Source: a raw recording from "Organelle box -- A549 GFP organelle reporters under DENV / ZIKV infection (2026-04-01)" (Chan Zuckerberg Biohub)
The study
Live human lung adenocarcinoma A549 cells, each well carrying one GFP-tagged organelle marker (SEC61B, TOMM20, EEA1 or CLTA), were filmed uninfected or after addition of Dengue or Zika virus, two wells per condition. The collection allows organelles and cell shape to be compared over time.

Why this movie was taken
It is one of 18 uninfected control fields with the SEC61B marker (wells A1 and A2; this one is A2), a reference for the infected wells. Nobody chose it for what it shows. Left panel: GFP-SEC61B, marking endoplasmic reticulum, as a maximum projection that may not span the whole cell depth. Right panel: label-free phase of the same field, one plane. Four frames, at 0, 6, 12 and 18 h after the first; filming began a few hours after virus was added to the infected wells. Scale 0.352 µm per pixel. Spinning-disk confocal; display gamma 0.7, fixed contrast, and the brightest parts can saturate. Bleaching, drift and focus are not corrected. Cells can move, divide or detach unseen between frames, so identities may be uncertain. Fields of one well may overlap.

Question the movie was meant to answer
Without virus, do the ER signal, cell shape, and cell number and position change over 18 h, and if so how?

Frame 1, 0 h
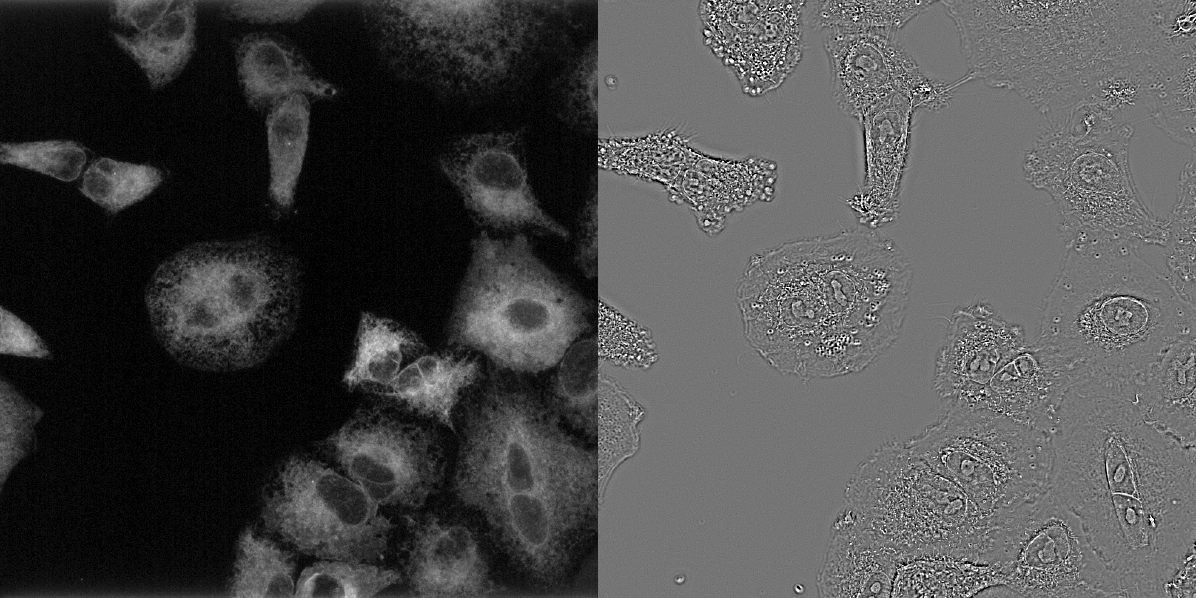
These A549 cells are epithelial-like lung carcinoma cells that adhere, crawl and divide. Their endoplasmic reticulum (ER) is one continuous membrane system, running from the nuclear envelope through dense perinuclear ER to peripheral tubules. SEC61B belongs to the Sec61 channel, through which new secretory and membrane proteins enter the ER, so its GFP tag reports where that membrane lies, not how actively it works. Dengue and Zika remodel ER membranes to replicate; these uninfected cells show what growth, movement and imaging do without virus.

At this first time point the ER looks intact and ordinary for interphase: SEC61B outlines dark nuclei, is densest around them and opens into a lacy network in thin margins. Signal differs between neighbours, probably through both expression and thickness, since compact cells stack more ER into a projection. The brightest compact group has closely apposed nuclei, with sharp envelope lines that suggest folded or lobed nuclei. Several cells sit in close pairs, perhaps recent sisters, and the broad, isolated cell appears to hold two nuclei. No clearly rounded mitotic cell is evident. The cells are subconfluent, clustered on one side with bare substrate elsewhere, leaving room to spread, migrate and proliferate.

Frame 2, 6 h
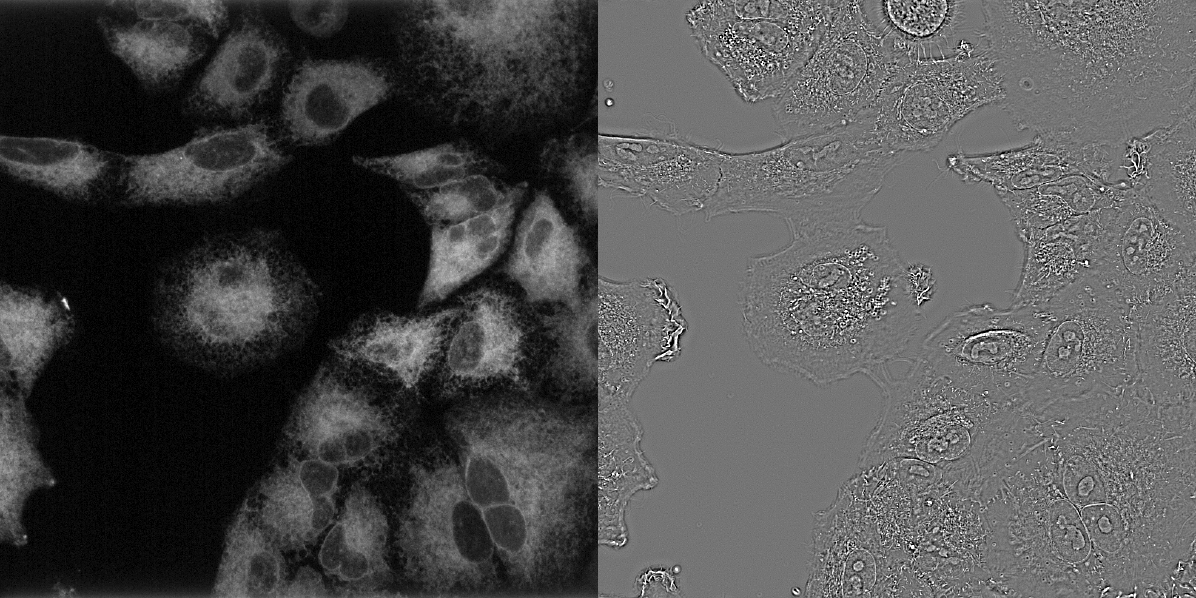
The uninfected cells have spread, crawled and rearranged while keeping the same ER organisation. Bare substrate falls from about 37% to 24% of the field. The granular pair is now long and flat and touches the broad cell, whose lamella has advanced toward its neighbours and joins one through thin membrane bridges. A cell entering from the field edge carries a ruffled margin, which fits actin-driven protrusion.

The two bright compact cells have probably moved apart and flattened. Their nuclei have grown from roughly 80-120 to 150-170 µm² in outline, as expected of sisters spreading after division, though identities across six hours are uncertain. Beside the gap, a tight group now has a smooth concave edge, probably drawn taut by contractile actin. Its dense ER comes up close to that edge, whereas the broad cell's ER stays about 10 µm farther back behind its lamella. In other epithelia, ER likewise packs densely at concave edges and forms tubules at convex ones (PMC12527913); here cell thickness could contribute.

A rounded cell with radiating retraction fibres, cut by the field edge, is probably in mitosis, but cells losing adhesion also leave such fibres (PMC10165398). The broad cell's second nucleus is veiled by ER and only faint in phase. Another large cell keeps the two abutting nuclei it had at 0 h, and a neighbour's nucleus now presses against them.

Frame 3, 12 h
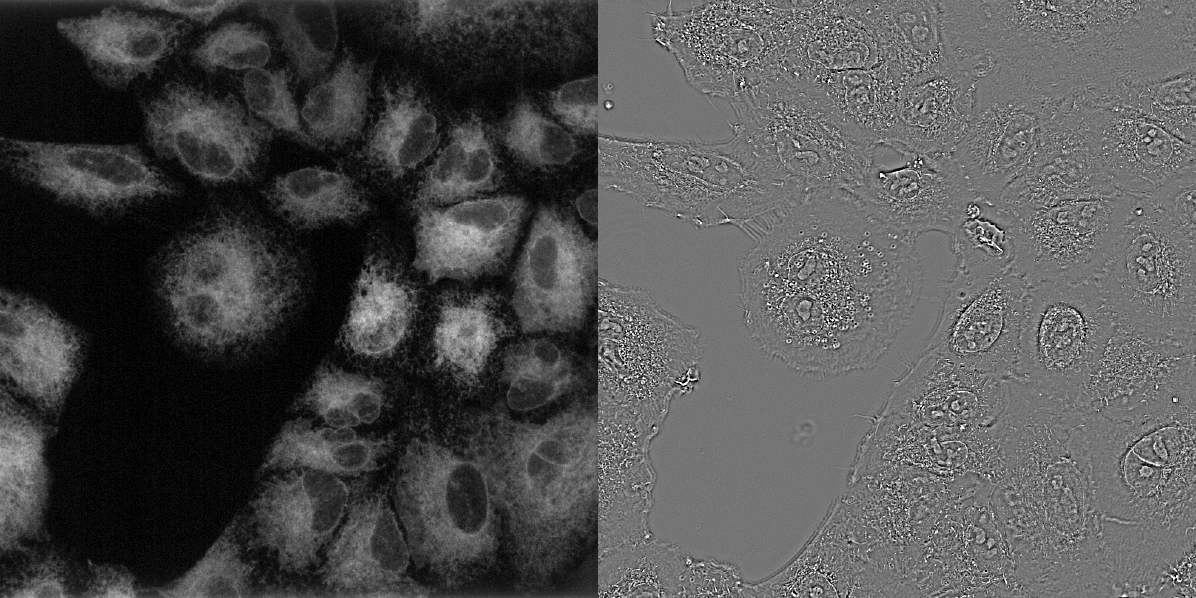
The uninfected cells go on closing the gap by crawling, spreading and probably dividing, and their ER keeps its normal layout. Cells in view rise from about 27 to 32, and bare substrate drops to about 15% of the field. The concave bay has filled with separate, rounder cells, so the tension that held its edge has relaxed or been redistributed. On the gap's other flank, cells now share a smooth border well over 100 µm long, consistent with an actin cable spanning several cells. The thin bridges from the broad cell to this flank have gone and a narrow slit parts them, so contacts form and break as the sheet advances.

The rounded cell is no longer seen, and smaller flat cells lie near its position. This fits completed mitosis and respreading, though detachment or immigration cannot be excluded. The broad cell has barely moved and again shows two nuclei in both channels, which strengthens the idea that it is binucleate.

SEC61B remains continuous with nuclear envelopes and opens into peripheral lace. In several cells it is heaped beside an off-centre nucleus. It is brightest in two compact cells, whose nuclei, outlined in phase, are now large at roughly 230-270 µm². If these are the earlier bright pair, they have probably grown toward division. Lobed nuclei and uneven ER therefore occur here without virus.

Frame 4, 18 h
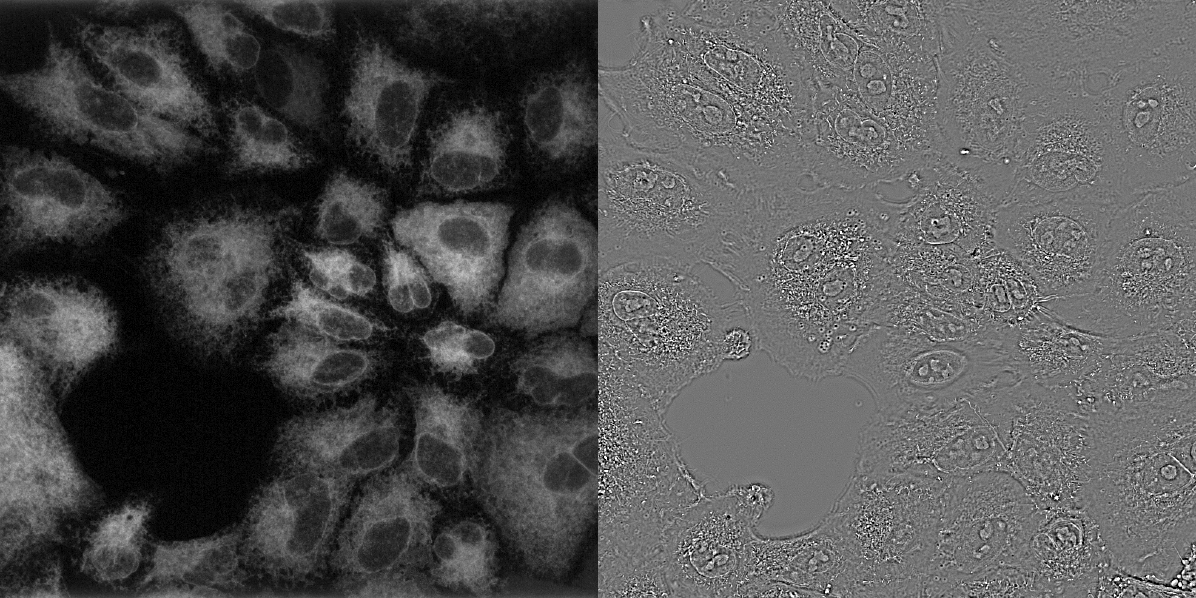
The uninfected cells have closed most of the gap: bare substrate falls from about 15% to 6% of the field, mainly a pocket roughly 70 by 50 µm bordered on all sides. Lamellae from the cells across the gap and from the broad cell have advanced and met, so crawling and spreading explain much of the closure. Smooth arcs still edge the pocket, consistent with contractile actin.

Beside the broad cell, the two bright compact cells have given way to a cluster that includes four small bright ones. Their nuclei are roughly 90-140 µm² in outline, about half the size of the bright pair's at 12 h. Two divisions are the likeliest reading, but no mitosis was caught and immigration remains possible. The number of cells in view is otherwise steady at about 32, so any divisions were offset by cells leaving the field or being lost. The broad cell keeps both nuclei; their axis has turned by about 45° while their spacing is similar, probably through cytoskeletal forces.

SEC61B still marks nuclear envelopes, dense perinuclear ER and lace. Over 18 h without virus, cell shape, position and crowding changed greatly, while ER organisation did not. Bright compact cells, dim neighbours and lobed nuclei are therefore baseline variation here.

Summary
The ER of these uninfected A549 cells is a continuous membrane network, and SEC61B shows it running from the nuclear envelope into dense perinuclear ER and peripheral lace. Its shape follows the cell: compact cells stack it thickly, whereas flat cells spread it thin.

At 0 h the cells were subconfluent, some compact or paired beside bare substrate. By 6 h they had flattened, moved and formed new contacts, and one rounded cell with retraction fibres was probably mitotic. By 12 h more cells occupied the field, a concave bay had filled, and a long smooth border edged the remaining gap, consistent with contractile actin. By 18 h lamellae had met and enclosed a pocket roughly 70 by 50 µm, and two bright cells with large nuclei had given way to a cluster including four small bright cells, probably by division. A broad, probably binucleate cell stayed within about 15 µm of its starting position. ER layout remained ordinary throughout, although its extent and brightness shifted with cell shape and neighbourhood.

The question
The movie answers this partly. Cell shape and position clearly change: bare substrate falls from about 37% of the field to 24, 15 and 6%, with the largest step between 0 and 6 h. Cell number, including cells cut by the edge, rises from about 24 to 27 and 32, then stays near 32 at 18 h. Division probably contributes, but six-hour gaps cannot separate it from immigration or exclude losses. SEC61B keeps its envelope, perinuclear and peripheral pattern in all four frames. Compact bright SEC61B bodies appear in several cells of one Zika field from this experiment by 12 h, but similar spots are rare here and in two other control fields, so no gross ER reorganisation is evident. Mean SEC61B signal over cell-covered area rises only about 10%, and almost nothing saturates. Projection, focus, bleaching and changing cells still prevent a trend per cell. One field cannot represent all controls or exclude fine ER changes.

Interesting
1. The broad cell has two nuclei at 0, 12 and 18 h, the second faint at 6 h. Another large cell keeps two abutting nuclei, each with one round nucleolus, in all four frames. Failed cytokinesis or fusion could explain both. I am fairly confident of the paired nuclei, but not of their origin. Frequent imaging with DNA and membrane labels would test this.

2. At 6 h the broad cell's lamella reaches far beyond its dense SEC61B network, while the cells at the concave edge carry dense ER almost to the margin. In other epithelia, edge curvature sets this difference, with ER sheets at concave edges and tubules at convex ones (PMC12527913). Thin ER could also be too dim or out of range, and cell thickness differs. I am moderately confident. Full-depth, minute-scale imaging with actin and microtubule labels would test it.

3. Two bright cells may pass through most of a cell cycle: nuclear outlines grow from roughly 80-120 µm² at 0 h to 230-270 at 12 h, then four bright cells with nuclei of 90-140 lie there at 18 h. Similar brightness would suit inherited expression level. The dim rounded cell at 6 h and a flat dim cell nearby later hint at the same, less surely. Confidence is moderate for division and low for inheritance. Frequent lineage tracking with a nuclear marker would test both.

